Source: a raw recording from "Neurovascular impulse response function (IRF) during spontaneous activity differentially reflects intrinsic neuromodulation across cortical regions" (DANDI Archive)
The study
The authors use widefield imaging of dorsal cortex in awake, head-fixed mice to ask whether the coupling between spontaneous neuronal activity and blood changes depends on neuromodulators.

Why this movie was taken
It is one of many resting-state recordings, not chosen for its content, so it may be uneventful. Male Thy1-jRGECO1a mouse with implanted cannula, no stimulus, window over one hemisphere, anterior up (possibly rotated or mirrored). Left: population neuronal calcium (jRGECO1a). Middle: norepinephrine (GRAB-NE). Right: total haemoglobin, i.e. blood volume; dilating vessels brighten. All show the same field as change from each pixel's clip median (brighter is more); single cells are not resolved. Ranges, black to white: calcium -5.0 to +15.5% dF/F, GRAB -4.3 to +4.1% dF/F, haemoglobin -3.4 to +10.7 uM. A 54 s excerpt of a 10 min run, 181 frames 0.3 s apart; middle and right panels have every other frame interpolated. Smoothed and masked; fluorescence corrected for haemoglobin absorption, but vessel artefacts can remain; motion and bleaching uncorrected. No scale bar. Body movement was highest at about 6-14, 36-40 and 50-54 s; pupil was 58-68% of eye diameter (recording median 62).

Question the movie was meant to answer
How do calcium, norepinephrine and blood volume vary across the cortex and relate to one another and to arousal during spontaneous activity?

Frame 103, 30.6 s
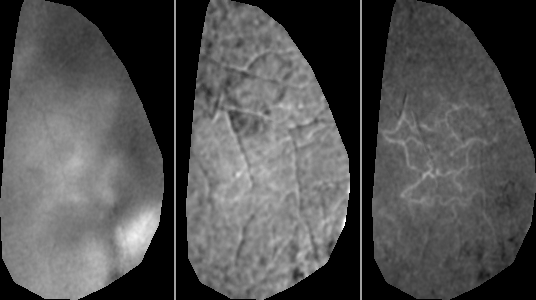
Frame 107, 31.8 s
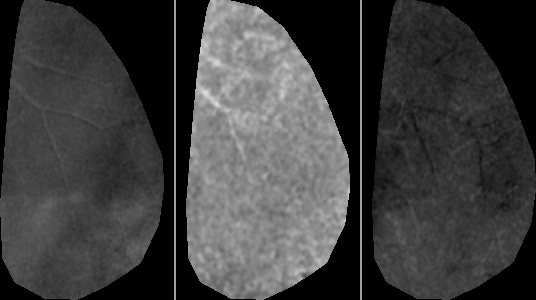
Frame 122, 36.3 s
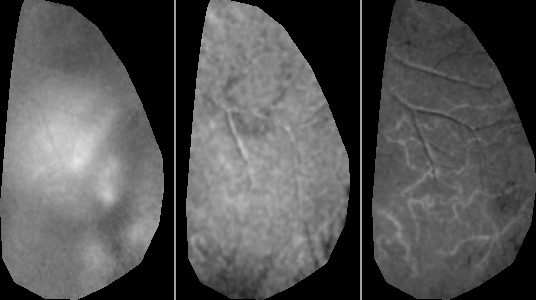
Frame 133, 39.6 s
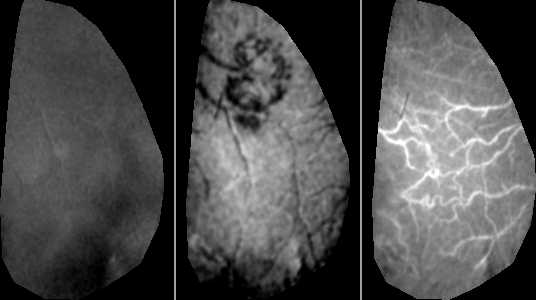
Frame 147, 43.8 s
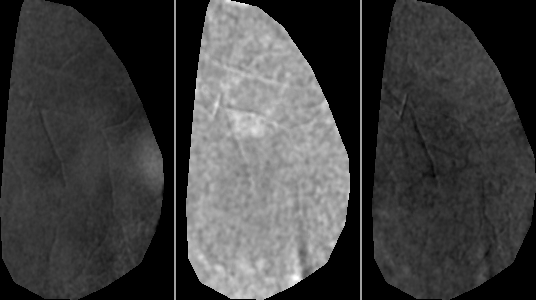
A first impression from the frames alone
Posterior arterioles narrow while the neurons beneath them fire at their strongest. Seen: posteromedial branches fill at 36.0-36.9 s, then stand out dark at 38.4 s while posterior calcium is very high, and refill at about 39.6 s. At 54.0 s posterior vessels are again dark while posterior neurons are above their median. At 38.4 s central winding arterioles are well filled at the same moment, so the sign differs within one field. Known: norepinephrine and arousal can constrict arterioles, and visual and somatosensory territories can have different supply. Inference: posterior vessels may receive net constriction, or lose blood to the dilating central territory (steal), before local coupling overrides it about a second after the 38.7 s burst. A simple delayed response to weak firing does not fit, because posterior cortex had been active since 35.1 s.

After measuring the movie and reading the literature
Some posterior vessels darken during strong movement
In some of this mouse's movement bouts, short vessel segments at the back of the cortex briefly lost blood while nearby neurons were active, but at the time singled out they were mostly not the small arteries that had just filled, and what they are and why they darken cannot be told from these movies.

The tests that would settle vessel class and cause cannot be run here: there are no raw images, oxygenation maps, diameters or whole-run averages, and no matched test in the blockade movie.

What is seen: at 38.4 s two short posterior segments read 1.3-2.3 uM below their median while posterior calcium is +10% and the centre is filling. The first reader's sequence, branches filling and then darkening, does not hold for this event. The vessel that fills at 36-36.9 s and the branch dark at 38.4 s are mainly different structures (122 of 597 px shared). The filled vessel is near baseline at 38.4 s (+0.26 uM), and posterior tissue is slightly positive. The local contrast dip is nearly a single real sample.

Does it recur? With the same mask against 200 shifted copies, local darkening appears in 3 of 5 bouts of this clip (2 of 4 not used for selection) and in 4 of 12 in a second movie of this mouse. The strongest bout of each movie shows it, but several 9-12 mV bouts in the second movie do not. In three other mice, held-out bins of high movement were dark in 3 of 3, 2 of 3 and 1 of 3. So it belongs to some strong bouts and is not a general movement response.

Nearest print is Eyre et al. (PMC11931294): veins and meningeal vessels lose haemoglobin at locomotion as arteries fill; Gao and Drew (PMC4181491) saw dural constriction beside pial dilation. I think vessels of that kind are the likeliest answer, at about 45%. Against it, the segments' raw signal tracks the arteriole beside them (r 0.84, 0.71), rises well above baseline at 39.6 s, and does not follow the large central vein.

Steal is not excluded for the segments, whose contrast runs opposite to central arterioles (-0.71, -0.66), although posterior tissue and centre rise together. Norepinephrine is not excluded either: GRAB improves cross-movie prediction (0.50 to 0.80), but it mirrors blood volume at zero lag and may carry absorption.

Part of the first reader's idea survives. Posterior arterioles and tissue do fall during firing at 12.6 s, 54.0 s and at 39.6 s in the second movie, by about 1.4-2 quiet SD for arterioles. The centre drops at the same moments, so a pressure or posture event is as likely as local constriction.

Could the processing make it? Median subtraction sets zero, not rest. One real HbT map per 0.6 s can alias pulse or breathing, and motion is uncorrected. Runs of several dark samples in both movies make this unlikely as the whole story. The 54 s excerpts limit counts. The source abstract already states that coupling to calcium fails at high arousal.

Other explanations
1. Steal or hydraulic displacement by the filling centre (about 12%). For: segment contrast is anticorrelated with central arterioles (-0.71, -0.66). Against: posterior tissue and centre correlate positively (0.79, 0.73) and peak together at 39.6 s. Not excluded for the segments.
2. Noradrenergic constriction (about 15%; more plausible for tissue). For: posterior GRAB is +1.8% at 38.4 s; calcium plus GRAB predicts posterior HbT across movies with r 0.80 against 0.50 for calcium alone. Against: GRAB and HbT are correlated -0.61 and -0.70 at zero lag, as residual absorption would give, so the gain is not independent. Receptor blockade was not matched: the vein maps aligned only at r 0.57 and the dark vessels seen there by eye lie elsewhere, so it is not used as evidence.
3. Pressure or posture affecting the whole field (about 15% for the segments; the leading account of the 12.6, 54.0 and second-movie 39.6 s dips). Central HbT drops too. Untested.
4. Motion or aliasing (about 13%). One sample per 0.6 s can alias pulse or breathing, and motion edges occur nearby. Against: darkening lasts several samples at 9-12.6 s and in the second movie at 30.6-34.8 s.
5. Ordinary lagged coupling alone. A calcium-only kernel gives +0.8 (fit) or +1.3 uM (cross-movie) at 37.8 s against -0.27 observed; residual SD 0.81, so a miss of only about 1.3 SD. It neither explains the lull nor is firmly refuted.

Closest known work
PMC11931294 (Eyre et al. 2025, opened in passages): awake mouse widefield HbT; at locomotion onset HbT falls in a large midline draining vein and in meningeal veins while barrel-region vessels rise; meningeal vessels do not later exceed baseline. Same: opposite signs of neighbouring vessels, movement context. Differs: identified vessels, many trials, onset timing (here clearest 2-5 s in), no exceeding of baseline in meningeal vessels (here raw HbT does exceed it).
PMC4181491 (Gao and Drew, abstract opened): most dural vessels constrict (29 constricting, 8 unresponsive, 3 dilating), all pial vessels dilate. Same: mixed signs in one field. Differs: two-photon diameters, somatosensory cortex.
PMC4922613 and PMC7556878 were seen only as search abstracts: global plus local haemodynamics in visual cortex; locomotion dilating somatosensory arteries.
Left as new: nothing established; only an unexplained brief posterior lull during firing.

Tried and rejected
Rejected: one vessel filling then darkening at 38.4 s; clipping and mask edge. Withdrawn from my first draft: general movement locking (only 6 of 16 unselected bouts); the blockade movie as evidence against norepinephrine; steal as nearly excluded; the 38.4 s contrast dip as multi-sample. Selection: the mask was chosen on the 38.4 s dip, so size there is circular. In rec_16137716 masks were chosen at 48.6-49.8 s, 18% of vein pixels are clipped black in frames 163-181, and held-out bins agree in only 1 of 3.

